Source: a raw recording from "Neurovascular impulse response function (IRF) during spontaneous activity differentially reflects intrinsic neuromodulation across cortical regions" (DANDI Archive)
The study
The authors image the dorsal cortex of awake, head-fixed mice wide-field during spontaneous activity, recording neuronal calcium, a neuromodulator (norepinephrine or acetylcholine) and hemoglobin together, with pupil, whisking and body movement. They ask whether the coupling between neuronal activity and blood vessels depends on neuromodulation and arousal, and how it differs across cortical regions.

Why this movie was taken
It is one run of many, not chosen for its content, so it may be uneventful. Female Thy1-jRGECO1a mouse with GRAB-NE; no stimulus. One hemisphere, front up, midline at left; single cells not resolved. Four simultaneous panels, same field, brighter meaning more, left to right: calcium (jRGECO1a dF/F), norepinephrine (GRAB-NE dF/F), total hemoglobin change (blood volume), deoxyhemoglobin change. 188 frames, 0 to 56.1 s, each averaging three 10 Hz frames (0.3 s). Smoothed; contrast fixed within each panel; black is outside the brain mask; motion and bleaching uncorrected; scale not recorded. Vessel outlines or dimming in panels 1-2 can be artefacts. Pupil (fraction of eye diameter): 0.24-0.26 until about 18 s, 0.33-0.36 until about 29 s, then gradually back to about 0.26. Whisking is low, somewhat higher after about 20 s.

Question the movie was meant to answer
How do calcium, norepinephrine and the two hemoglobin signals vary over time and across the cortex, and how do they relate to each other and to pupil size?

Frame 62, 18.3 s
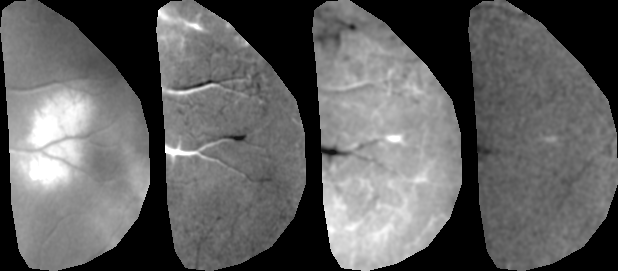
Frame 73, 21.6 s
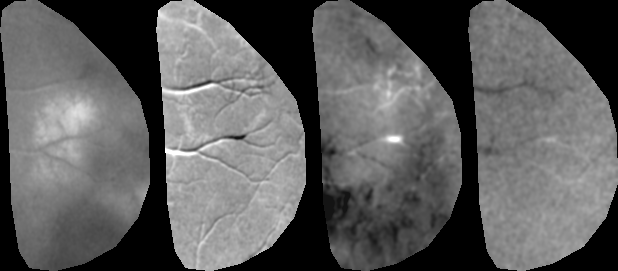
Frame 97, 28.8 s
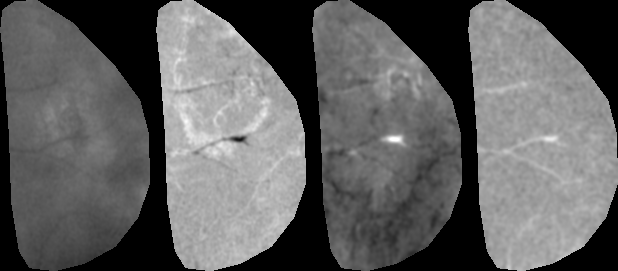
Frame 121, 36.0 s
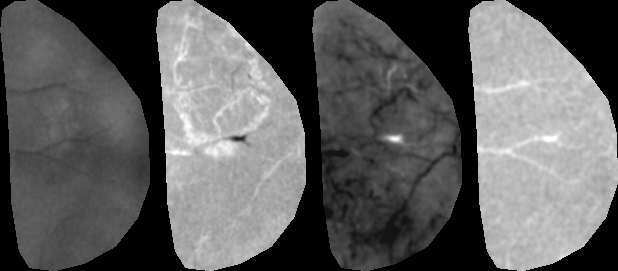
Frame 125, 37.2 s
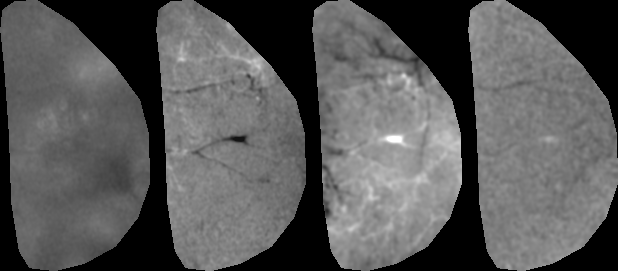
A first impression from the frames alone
Low blood volume without matching deoxygenation during arousal. Seen: at 27.0 s arteries are dark and blood volume is among the lowest of the run, yet tissue deoxyhemoglobin is moderate and the anterior and central veins are low in it. At 36.0 s blood volume is again very low, but deoxyhemoglobin stays below the levels at 15.9 and 44.7 s, when blood volume is higher. The notes call the two signals roughly opposite, so these exceptions suggest the relation shifts with state. Known: total hemoglobin reports volume, not flow. Inference: with norepinephrine raised, vessels may hold less blood while flow or oxygen delivery stays matched to demand, so constriction need not mean poor supply. Sensorimotor bursts locally flushing the veins, lag between the signals or optical crosstalk could also explain it.

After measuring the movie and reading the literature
Low blood volume without deoxygenation during arousal
In one aroused period, this mouse's cortex held less blood for about 15 seconds without the usual build-up of deoxygenated blood, but this could reflect raised neuronal activity, faster breathing or the slowness of the change, and it is not evidence for an effect of norepinephrine in its own right.

First, what was not tested or went against the idea. Flow, breathing and arterial oxygen were not recorded, so "supply stays matched" is inference. With slow blood-volume change and calcium both in the model, no movie of six keeps a shift in the predicted direction, and one reverses. These variables overlap with the single aroused episode, so that result shows confounding, not absence.

What is seen: in quiet, total hemoglobin swings every few seconds and deoxyhemoglobin mirrors it about 0.3 s later (r near -0.9). At 18 s the pupil dilates and a large sensorimotor calcium burst is followed by a deep, hemisphere-wide fall in deoxyhemoglobin. Blood volume then drops and stays mostly low until 36 s. In frames matched for low volume, deoxyhemoglobin averages +1.9 uM in quiet (n=23), -0.3 at 21-30 s (n=11) and +0.7 at 30-36 s (n=11). All sampled pixels and the large veins share the early shift. So 27.0 s is a genuine exception; 36.0 s is largely lag and recovery.

Could the processing make it? Averaging three frames and 1.5 px smoothing cannot create a 15 s shift. A slow filter or drifting baseline in the authors' processed movies could. A linear trend leaves the main result (-1.27 uM) but removes it in three of five other movies. The clip was drawn from the half of the run where pupil varies most, and covers 56 s, so it cannot say how common this is.

Cause: the shift has the same sign in five of five other movies (-0.97 to -1.63 uM), with circular-shift p<0.05 in three. Calcium accounts for most of it in the main movie (-1.22 to -0.34). The posterior cortex first looked like an exception, keeping -1.21 uM after local calcium, but local plus global calcium leaves -0.21. Calcium, norepinephrine and pupil rise together, and the norepinephrine panel is partly contaminated by blood (r -0.84 with volume).

My reading, about 55%, is global activation with washout of deoxyhemoglobin over a low-volume vascular tone. Timescale and breathing remain live. Zhang et al. (PMC6893036) already showed oxygenation rising without more blood in frontal cortex of running mice. What is left is one volume-matched example in spontaneous arousal: a real pattern, of a known kind, with an unresolved cause.

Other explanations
1. Timescale (20%): sustained volume changes may carry less HbR than fast oscillations in any state. For: splitting HbT into fast and slow parts cuts the main shift to -0.52 [-0.98, 0.16] (posterior -0.41 [-0.83, 0.11]); fast slope -1.33, slow +0.22. Against: slow HbT is collinear with the episode; one 2-s stretch of sustained quiet low volume still shows HbR +0.67 against -0.14 in arousal.
2. Faster breathing raising arterial oxygen (15% as main cause, may coexist). For: hemisphere-wide; shown in locomoting mice (PMC6893036). Breathing unmeasured here.
3. Slow drift or baseline of the processed movies (5% in the main movie, more likely in some others). A linear trend leaves the main shift at -1.27 but abolishes it in 3 of 5 others. Quiet posterior blocks drift from about +0.7 early to -0.6 late.
4. Local venous flushing by sensorimotor bursts: not sufficient alone, since all sampled pixels shift and posterior cortex survives local calcium; distant flow could still reach it.
5. Lag: excluded for 21-30 s, explains much of the 36.0 s example.
6. Optical crosstalk or brightness (5%): vein contrast shifts too and spatial calcium-HbR coupling peaks at 0.9-1.2 s, but global calcium-HbR coupling is at zero lag (r -0.57), so HbR absorption may contaminate the calcium panel and make calcium an over-strong covariate.
7. Norepinephrine as specific driver: not separable. Slow r with calcium 0.83, HbT-norepinephrine r -0.84 includes hemodynamic contamination.

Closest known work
Nearest opened: PMC6893036 (passages), Zhang et al. 2019. In awake mice locomotion raised cortical oxygenation widely, including frontal cortex where volume and flow were unchanged or fell, and even with vasodilation blocked; it was tied to respiration. Same: oxygenation kept or raised without more blood in an active state. Differs: locomotion, respiration measured, no norepinephrine sensor or calcium imaging. Left as new: only the volume-matched quiet versus aroused comparison in spontaneous, low-whisking arousal, in one episode.
PMC3519408 (not openable): Bekar et al. 2012, title 'The Locus Coeruleus-Norepinephrine Network Optimizes Coupling of Cerebral Blood Volume With Oxygen Demand'; by title the reader's idea.
PMC12516802 (opened): review proposing that noradrenergic vasoconstriction redistributes flow to active regions.
PMC10592480 (opened, passages): Thy1-jRGECO1a wide-field with HbO, HbR, HbT and pupil; no HbT-HbR state comparison in the passages read.
PMC11177117 (opened): a similar four-channel system; jRGECO1a contributes 3-9% of signal at 470 nm.
PMC9010417, PMC7758068 (opened): locomotion and sleep hemodynamics; no matched-volume result in the passages read.

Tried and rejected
Posterior cortex as an activity-independent exception: rejected (local plus global calcium -0.21 [-0.56, 0.30]). Pupil as the general ordering variable: fails in rec_16124018; an added pupil term raises R2 only from 0.81 to 0.82 in the main movie once calcium is in, and its sign turns positive in three other movies. Norepinephrine with HbT regressed out: p<0.05 in the main movie only. Lag, clipping and whole-field brightness as full explanations: rejected for 21-30 s. Tests that cannot be run here: full runs, respiration, flow, raw reflectance, authors' filtering.

